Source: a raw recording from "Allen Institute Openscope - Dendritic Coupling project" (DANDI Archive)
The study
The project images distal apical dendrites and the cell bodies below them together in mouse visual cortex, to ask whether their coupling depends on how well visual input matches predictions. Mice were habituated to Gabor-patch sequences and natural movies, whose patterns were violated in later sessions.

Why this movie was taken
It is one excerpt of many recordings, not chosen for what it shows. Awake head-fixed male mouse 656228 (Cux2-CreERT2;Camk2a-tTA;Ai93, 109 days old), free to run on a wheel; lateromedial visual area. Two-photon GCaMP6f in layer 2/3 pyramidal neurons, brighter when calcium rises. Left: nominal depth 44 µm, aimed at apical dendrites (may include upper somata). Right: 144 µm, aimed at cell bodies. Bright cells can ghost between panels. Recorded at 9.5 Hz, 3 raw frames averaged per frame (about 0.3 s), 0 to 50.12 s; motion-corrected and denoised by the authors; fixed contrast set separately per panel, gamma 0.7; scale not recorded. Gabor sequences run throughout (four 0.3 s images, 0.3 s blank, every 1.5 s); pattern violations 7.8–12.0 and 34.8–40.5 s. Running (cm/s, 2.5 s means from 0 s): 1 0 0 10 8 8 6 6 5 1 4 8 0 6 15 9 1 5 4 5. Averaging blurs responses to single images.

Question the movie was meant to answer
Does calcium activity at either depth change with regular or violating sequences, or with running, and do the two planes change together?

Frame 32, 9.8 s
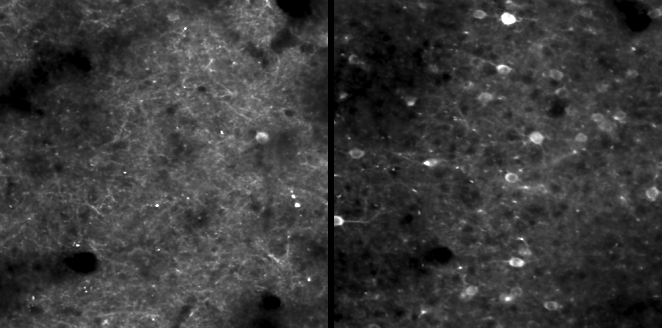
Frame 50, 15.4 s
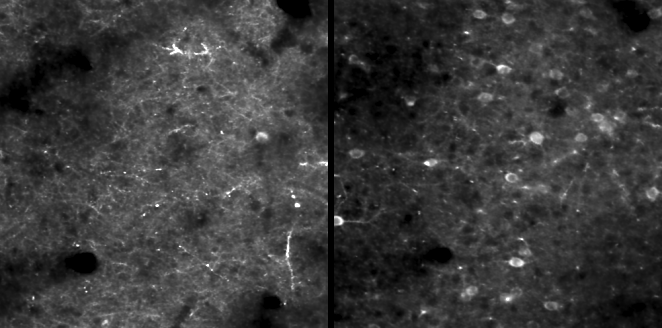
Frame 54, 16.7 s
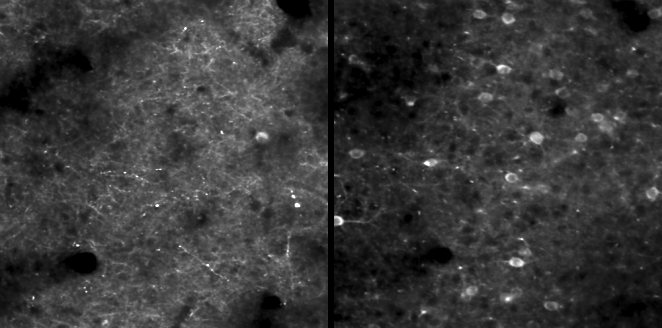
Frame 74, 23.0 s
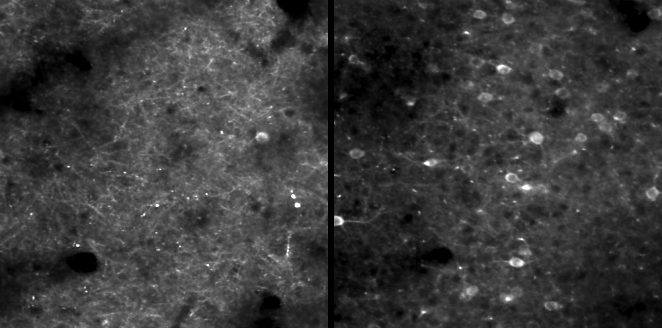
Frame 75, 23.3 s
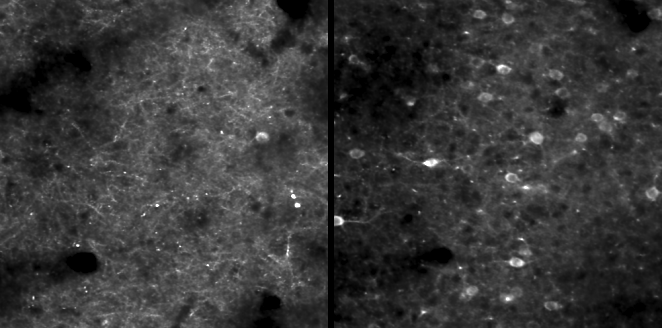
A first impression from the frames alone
A second sequence-locked unit: all six noted events of this soma fall 0.1-0.4 s after a sequence start. The notes treat this cell's bursts as isolated or as confounded with running and violation. If sequence onsets are laid out every 1.5 s from the stated violation start (7.8 s), its events at 9.5, 17.0, 20.2, 21.4, 41.0 and 44.1 s come about 0.2, 0.2, 0.4, 0.1, 0.2 and 0.3 s after an onset. They occur in one violating and five regular sequences, and both while running and nearly still. A response to the first image explains this more simply than running or surprise does, with most sequences skipped. The first burst is the largest and falls early in running and violation, so gain could still depend on state. The phase pattern was found after the fact, has 0.3 s resolution and rests on six events.

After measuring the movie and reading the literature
Visual neuron fires at picture-sequence start, often skipping
In one 50-second clip, one nerve cell in a mouse's visual cortex gave six large calcium flashes, each starting as a new picture sequence began (6 of 33 sequences), which fits an ordinary, unreliable response to the first picture, although one smaller flash did not fit and the pattern was not seen again on another day.

The deciding tests, full-session alignment with image and orientation labels and trials without the first image, cannot be run on this clip. The one repeat test that could be run, the putative same cell in a Gabor movie a week earlier, came out negative: two events at scattered phases. What follows is therefore about one cell in 50 s.

Seen: the ring-shaped soma gives six large transients, and 6 of 6 rise most steeply 0.06-0.33 s after a sequence start. Locking is specific to the 1.5 s period, survives jitter that keeps slow bunching (p 0.001), and stays at about p 0.03 after allowing for some 59 candidate units. A seventh, smaller transient at 14.5 s is off phase and weakens it to p 0.015-0.018. Two rises begin in a frame that spans onset, so a late response to grey is possible.

Could processing have made it? Averaging three frames gives a 0.315 s sampling step, which limits latency but is shared by the random-frame null. The authors' denoising may smear rises in time but has no access to the 1.5 s cycle; the denoised natural-movie clip shows no locking (0 of 6 units, p 0.68), nor do the two denoised Gabor clips from the other mouse. Gamma was undone; clipping affects event size, not onset. Excerpting matters more: 50 s of a much longer session, with the cell picked after the fact, could favour a lucky alignment. Movement and cell mixing are excluded.

Other units of the panel support stimulus drive in this mouse: with this cell left out, 5 of 7 active units are individually locked, at several phases, and 3 of 5 on day 102. It does not extend to mouse 690226.

Untested: cause. Response to the start of the sequence is the simplest account (about 80%), but image content and contrast onset cannot be separated. Neither running (p 0.49) nor violation (1 of 7 against 5 of 26 sequences) predicts which sequences respond. However, the two largest events come right after violating sequences (p 0.13), so the claim that surprise has no influence on size is not warranted. Orientation tuning may explain the 27 skipped sequences, by analogy with the earlier project; the record does not say so.

Element-selective layer 2/3 cells in ABCD sequences are in print for primary visual cortex (PMC10849505), and sequence-aligned Gabor responses of single ROIs are captioned in PMC10860604. What is left as new is a single lateromedial example. The finding is real but ordinary; its use is as a caution against reading bursts in this clip as effects of running or surprise.

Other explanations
1. Chance alignment noticed afterwards: about 10%. Corrected p about 0.03 for this cell, chosen after the fact; the off-phase event and failure to repeat favour it; group locking without this cell is against it.
2. Late response to grey or to image 4 switching off: about 10%. Two rises begin in a frame spanning onset; other units peak in grey; a grey-anchored window also counts 6 responses because it overlaps the A window, and B counts 4. The steepest rises all follow A onset.
3. Running or surprise as sole trigger: about 3%; as a gain on amplitude: open. Responses occurred in 1 of 7 violating and 5 of 26 regular sequences (Fisher p 1.0). Running does not separate responding sequences (p 0.49). But the two largest events both come in sequences directly after a violating one (2.25 and 1.67 against 0.74-1.00; p 0.13), so a post-surprise gain is neither shown nor excluded; n is 6 and the sizes are clipped.
4. Slow excitability gating which sequences respond: compatible but not shown; the longest silent gap is 13 sequences, p 0.25.
5. Learned anticipation: about 3%, untestable.
6. Two cells, crosstalk, motion: under 2%.

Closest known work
Nearest: PMC10849505 (opened in passages). Same: mouse L2/3 two-photon imaging, ABCD image sequences separated by grey, cells selective for single elements (40.8% before and 27.1% after training) and grey-responsive cells. Differs: V1, gratings, trial averages.
PMC10860604 (opened in passages): same 1.5 s A-B-C-D-grey Gabor design and L2/3 somata, sequence-aligned ROI traces, orientation decoded from A images. Differs: centred on D versus U, other mice.
PMC10192216 (opened in passages): patch positions redrawn each day, mean orientation drawn per sequence from four values, onset transients averaged over ROIs. Differs: block onset, not single sparse cells.
PMC7092962 (search abstract only): about half of mouse V1 neurons respond to gratings.
Left as new: only that this one lateromedial cell did so in this clip.

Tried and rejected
Motion, neighbouring-cell mixing, duplicated frames, neuropil and crosstalk as causes. Other periods. Running or violation as sole trigger. Clustering of responding sequences in time (p 0.25). Shared choice of sequences with another onset-locked unit: 3 of 6, with 2 expected by chance. Same cell in two other sessions: no repeat. The interval-shuffle null was set aside as uninformative (p 0.15). The blank segment has only one unit with 3 events (p about 0.01), too few to judge.

